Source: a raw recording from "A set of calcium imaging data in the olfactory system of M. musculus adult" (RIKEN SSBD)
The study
The authors use in vivo two-photon GCaMP imaging in adult mice to record sensory neuron cell bodies, their axon terminals in glomeruli, and mitral/tufted cells, comparing activity during nasal airflow and during odors at several dilutions.

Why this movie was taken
It is one of a series pairing two odors (benzaldehyde, valeraldehyde) with periodic or continuous nasal airflow. Here the odor is valeraldehyde 1:100 under continuous airflow instead of sniff pulses (inferred from file labels; the odor itself may be pulsed). The target is mitral/tufted cells, inferred to be dendrites in glomeruli; GCaMP variant not recorded. Both panels show the same 509 x 24 µm strip. Top: gray fluorescence, fixed contrast, lightly smoothed. Bottom: dF/F against the 47-52 s mean, 4 µm blur: black no change, red +30%, yellow +80%, white +150% or more, blue -25%, cyan -50%. 207 frames, 0.106 s apart, each the mean of 3 scans, covering 47.0-68.8 s of a 76 s recording. Stimulus times are not recorded; odor onset near 54 s is only inferred from sampled trials of the series. No motion or bleaching correction; detector offset not subtracted. A second recording has the same caption.

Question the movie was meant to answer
Does fluorescence in the strip change around odor presentation under continuous airflow, and if so where, when and in which direction?

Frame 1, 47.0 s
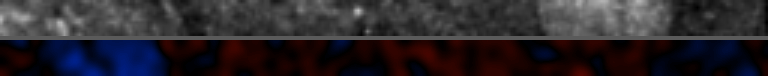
The strip crosses the glomerular layer of the olfactory bulb, probably cutting through apical dendritic tufts of mitral and tufted cells. In the mouse, sensory neurons expressing the same odorant receptor converge on a glomerulus and release glutamate onto these tufts, while periglomerular and short-axon cells limit both the input and the output. GCaMP reports dendritic calcium, so a rise suggests excitation and a fall suggests loss of ongoing activity, often through inhibition or weaker sensory input. Airflow itself can drive sensory neurons, partly through their mechanosensitivity [PMC12506969]. Here the flow is continuous, so the experiment asks what valeraldehyde does to the bulb's output neurons without a sniff-like rhythm in the flow.

This frame comes before the inferred odor onset. One compact domain about 85 µm across has high resting fluorescence and a sharp border, as expected for a single glomerulus, and it sits close to its baseline. Toward the opposite end, a domain of similar width averages about 7% below its own 47-52 s mean. That mean includes later frames, so its tufts must be brighter at other moments in the window, probably because of spontaneous or airflow-driven activity. Elsewhere, weak mottled deviations are within what noise could produce. The bulb is therefore not uniformly quiet before odor.

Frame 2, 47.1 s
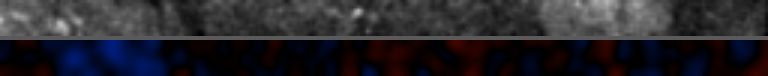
The tufts hold their state over this tenth of a second, with no excitation or inhibition that stands out from noise. The domain that began below its baseline is still about 6% low across much of the same width, so its deficit repeats in an independent sample and is probably real calcium rather than a single noisy reading. It may be slightly shallower, but that difference is within frame-to-frame flicker. A lull between periods of stronger tuft activity would explain it; the small bright puncta hold their places, which argues against tissue movement.

The weak deviations elsewhere rearrange or change sign, as expected from photon noise; dendritic calcium reported by GCaMP usually decays over hundreds of milliseconds, so a real transient should outlast one frame. The brightest glomerulus-like domain stays near baseline. That flatness does not say why it is bright: its tufts may hold more GCaMP, or they may be steadily active, and a change measured against its own mean cannot separate the two.

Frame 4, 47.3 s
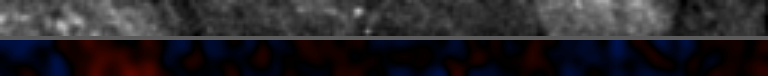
The tufts in the domain that had been low may now be recovering together. Over about 0.2 s their calcium signal climbs from roughly 6% below baseline to about 3% above it. The rise spans most of the same 70 µm or so, while the tissue at its outer flank stays slightly low and the bright glomerulus-like domain stays near baseline. This fits the earlier reading of a lull, although an excursion this small above baseline is not yet evidence of a burst.

Such unity is expected if tufts in one glomerulus share sensory input; in other work, the dendritic signals of sister mitral cells are highly correlated [PMC13066794], and gap junctions and glutamate spillover probably contribute. Because this precedes the inferred odor onset, any drive is probably spontaneous, airflow-related or linked to breathing, though the movie cannot separate these. One frame above baseline is not a sustained transient, and a small focus shift remains possible.

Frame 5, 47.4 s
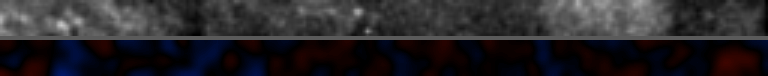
The tufts of the far-end domain do not build on their small rise: a tenth of a second later their signal is a patchwork averaging 1-2% below baseline, with its flank nearest the bright puncta slightly lower. The rise was therefore at most a brief, weak fluctuation, not a sustained shared transient. A fall of a few percent in 0.1 s is not too fast for GCaMP, so weak tuft activity ebbing and recovering remains possible beside noise or a momentary focus change. The puncta stay in place, so sideways movement is an unlikely cause.

Beyond the bright glomerulus-like domain, dim tissue about 30 µm wide rises by about 3% on average. Low resting fluorescence magnifies small fluctuations in dF/F, so tuft excitation there would need to persist to be credible. The bright domain itself stays near baseline.

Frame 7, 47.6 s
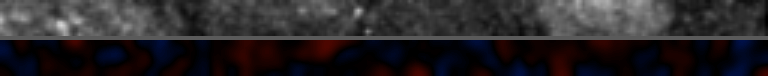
The tufts show no convincing change in activity, though one stretch may be slightly more active. Dendrites in the dim tissue leading up to the small pair of puncta near mid-strip rise by about 4-5% across about 90 µm, then remain patchily about 2% above baseline a tenth of a second later. A small calcium transient fading with GCaMP's decay would look like this, perhaps from spontaneous or airflow-driven input. Two frames of a signal this close to the flicker do not establish it, however. The puncta stay in place, which argues against a large sideways shift but not a small change of focus.

The rise in the dim tissue beyond the bright glomerulus-like domain is gone within a tenth of a second, and a similar one at the opposite end of the strip comes and goes as fast, so both are probably noise or weak fluctuations. The bright domain stays close to baseline.

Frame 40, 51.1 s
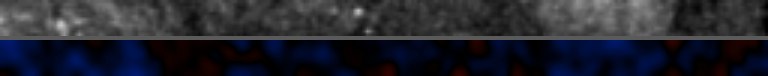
The tufts in the domain at the far end from the bright glomerulus swing slowly between weak activity and a lull. Their signal rises together to about 10% above baseline at 49.5-49.6 s, staying raised for roughly half a second, then sinks; from 50.6 s to the current frame it averages about 5% below, with deeper patches. The swing stops near the domain's inner border, about 100 µm from the end of the strip. Its duration and shared extent suit a change in mitral/tufted activity, perhaps through varying input from sensory neurons or periglomerular inhibition. The idea of a lull between periods of activity therefore gains support. The puncta hold their places, so movement is less likely.

The bright glomerulus also wavers by about 5% in both directions, rising near 48.3 s and dipping near 49.8 s, and it is about 4% low now, too shallow and brief to count as inhibition. The rise in the dim tissue near the puncta has not lasted. All this precedes the inferred odor onset, so the baseline itself drifts locally, and a small decrease during odor would need caution.

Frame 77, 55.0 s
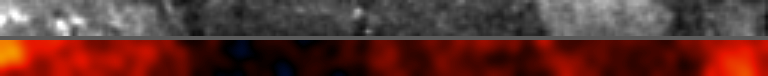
Valeraldehyde has probably reached the nose, because tufts in at least five glomerulus-like domains are excited in a staggered order. Dendrites between the dark gap and the mid-strip puncta rise first, at 54.5 s, by about 15%. The bright glomerulus follows 0.1 s later and reaches about 40%. By 54.7-54.8 s the far-end domain and a roughly 35 µm patch beyond the bright glomerulus join in, the patch reaching about 40% and the far end peaking near 80% at its edge. The tissue between the puncta and the bright glomerulus rises with them, by about 15%. Sharp borders, separate timing and steady puncta argue against movement. Different receptor affinities could set such latencies; in other work, inhalation-linked glutamate input to these dendrites also varies in onset between glomeruli [PMC8059884].

The two early domains have already fallen, the first to near baseline and the bright glomerulus to about 11%, while the late domains remain raised. A brief pulse of sensory drive or periglomerular inhibition could end the early responses; inhalation timing cannot be excluded. The falls take 0.2-0.4 s, so calcium here clears quickly enough to follow sub-second changes in drive.

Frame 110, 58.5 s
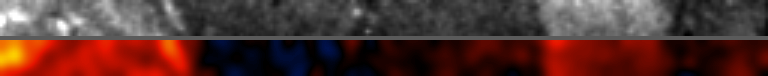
Valeraldehyde-responsive tufts now fire in a rhythm of about 1.65 Hz, one calcium transient every 0.6 s, even though the airflow is labelled continuous. The bright glomerulus falls from roughly 34% above baseline to baseline by 58.1 s, climbs again to about 30% by 58.3 s and is falling now; its peaks have shrunk from about 50% since 55.4 s, probably through adaptation or growing inhibition. The far-end domain trails it by about 0.1 s in each cycle. A repeat trial of this condition shows transients at nearly the same clock times, which free breathing would not produce, so odor delivered in timed pulses is the likelier source. Distinct phases and steady puncta make movement an unlikely cause.

A slanted process at the far-end domain's inner border built up over the first second, to nearly 50% by 55.7 s, and now swings between about 20% and 40% without returning to baseline in the troughs, suggesting sustained excitation or slower calcium clearance. The patch beyond the bright glomerulus has weakened from about 40% to about 10%. Dendrites between the dark gap and the mid-strip puncta lead each cycle by about 0.15 s, so they peak while the bright glomerulus is still low. Their transients have faded from about 15% to 4%, and they dip only 2-3% below baseline between them, too little to claim lateral inhibition.

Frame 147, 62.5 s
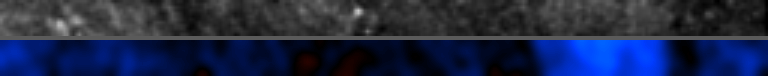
The tufts have moved from rhythmic odor-linked excitation to suppression, deepest in the bright glomerulus. It keeps giving a transient every 0.6 s, the last peaking at about 23% near 60.2 s, then drops below baseline by 60.5 s and reaches about 25% below within a second. It still averages about 23% below, approaching 30% in places, and because the detector offset is not subtracted the true fractional loss is larger. Its raw fluorescence is now close to that of neighbouring tissue, so much of its earlier brightness probably reflected ongoing calcium activity.

The far-end domain and the patch beyond the glomerulus sit about 10% low. The slanted process outlasts the others, returning to baseline only around 61.4 s. Dendrites near the mid-strip puncta stay within about 3% of baseline. This selectivity, the sharp glomerular border and the steady puncta argue against bleaching or a focus shift as the main cause.

The 0.6 s rhythm is absent after the fall, for about three cycles, so its drive has stopped. Valeraldehyde has probably ended, leaving adapted sensory neurons less responsive to airflow. In other work, suppressed calcium in these dendrites is nearly always matched by reduced glutamate input [PMC8059884], which favours this reading, though post-odor activity opposite to the odor response has also been linked to bulb inhibition and intrinsic adaptation [PMC13066794]. Without stimulus times, suppression during continuing odor remains possible.

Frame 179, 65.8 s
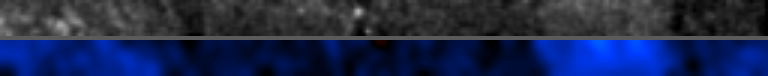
The mitral/tufted tufts remain suppressed, steadily in two domains and unevenly in the far-end domain. The far-end calcium signal wanders between about 4% and 16% below baseline over these 3 s and is now about 13% low, ending near its inner border, so the domain fluctuates within a lowered state rather than sinking progressively. The bright glomerulus holds about 16-25% below throughout, and the patch beyond it stays about 11% low with very little variation. Dendrites near the mid-strip puncta are within about 5% of baseline, which still argues against uniform bleaching.

The low state has hardly recovered in 3 s, so it is not GCaMP decay or a cycle trough. Such persistence fits a lasting loss of ongoing sensory input, probably because odor-adapted receptor neurons respond less to airflow, better than brief periglomerular inhibition alone. Weaker airflow would have the same effect, and its timing is unknown.

The bright glomerulus eases slightly at 65.4-65.5 s, then falls again. This single small swing is an isolated fluctuation; the 0.6 s rhythm does not return in this interval.

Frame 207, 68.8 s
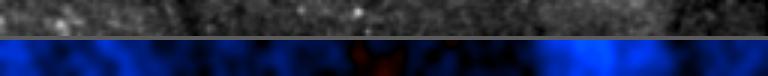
The bright glomerulus's tufts remain suppressed, now about 8 s after the fall, while the far-end tufts waver. The far-end domain eases from about 14% below baseline at 67.8 s to about 4% below at 68.5 s, then sinks again to 12-13% by 68.7 s. The bright glomerulus stays roughly 15-23% low, easing slightly over 68.2-68.6 s. These swings are irregular and no larger than the spontaneous ones before odor, so they are not evidence of a residual odor rhythm.

Suppression is now convincing in three domains. The patch beyond the bright glomerulus has stayed about 10% low with almost no variation, well outside its pre-odor range. The far-end domain is less steady, but its one-second averages since the fall, 6-14% below, are deeper than any before odor. Dendrites between the bright glomerulus and the puncta are within about 4% of baseline, which again argues against uniform bleaching.

The strip therefore shows staggered, domain-specific excitation from about 54.5 s, rhythmic at one transient per 0.6 s, followed from about 60.5 s by selective suppression. Reduced sensory drive after adaptation probably explains the latter, with odor ending near 60.5 s, but persistent inhibition or altered airflow cannot be excluded.

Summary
In each glomerulus, mitral/tufted tufts read the input from one receptor type, and local interneurons restrain it. From 47 to 54 s the domains only fluctuated: the far-end tufts rose about 10% near 49.5 s and then dipped, and the bright glomerulus sank about 5% from roughly 51 s, briefly by 11%. From 54.5 s tufts in five domains were excited in a staggered order. The bright glomerulus then gave ten evenly spaced calcium transients until 60.2 s, one every 0.61 s (about 1.65 Hz). Its peaks shrank from about 50% to 23%, probably through adaptation or growing inhibition. Between 60.4 and 61 s this glomerulus switched to 20-25% below baseline and stayed low to 68.8 s, with slight easing. The patch beyond it stayed about 11% low and the far-end domain 6-14% low on one-second averages, deeper than its pre-odor dips, while dendrites near the mid-strip puncta stayed within about 5% of baseline. The abrupt switch suggests that odor ended near 60.5 s.

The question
Yes, in both directions, though the stimulus link is inferred. The bright glomerulus, the dendrites between the dark gap and the puncta, the tissue between the puncta and the bright glomerulus, the far-end domain and the patch beyond the bright glomerulus rise at 54.5-54.8 s. Rhythmic excitation lasts to about 60.4 s; lasting suppression of the bright glomerulus, the patch and the far-end domain follows. Regional differences and stable puncta argue against uniform bleaching or movement. The repeat recording shows the same order, the same ten transients and the same suppression, except that its far-end domain partly recovers. Benzaldehyde recruits these domains in other proportions, so the pattern depends on the odor. Stimulus times and an odor-free control are still missing. In periodic-airflow trials several domains already pulse at about 1.65 Hz before odor; with continuous flow they do not, so the pulsing here comes with the odor and not from a sniff-like flow.

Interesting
1. The bright glomerulus drops below baseline almost at once after its last transient and stays there for 8 s. Adapted sensory neurons may have lost their airflow-driven activity, or inhibition may persist. In other work, suppressed tuft calcium nearly always accompanies reduced glutamate input [PMC8059884], which favours the first. The drop is convincing; its cause is not. Image sensory terminals alongside the tufts, block GABA-B receptors, and vary the airflow after odor.

2. Its 1.65 Hz rhythm starts and stops with the response, with none before or after. The transients fall at nearly the same clock times in the repeat trial, within about 0.03 s, and the benzaldehyde continuous-flow trials share the same period. Timed odor pulses are therefore more likely than free breathing. I am confident of the rhythm, less so of its source. Record valve commands and respiration, and change the pulse rate.

3. Domains keep their own phase in every cycle: dendrites between the gap and the puncta lead the bright glomerulus by about 0.15 s, and the far end trails it by about 0.1 s, in both valeraldehyde continuous-flow trials. In the benzaldehyde ones the far end instead leads by about 0.1 s, so the lag is not fixed wiring or scan timing; receptor affinity or odor-specific inhibition could set it. The order is convincing, its cause open. Use faster scanning and a range of dilutions.

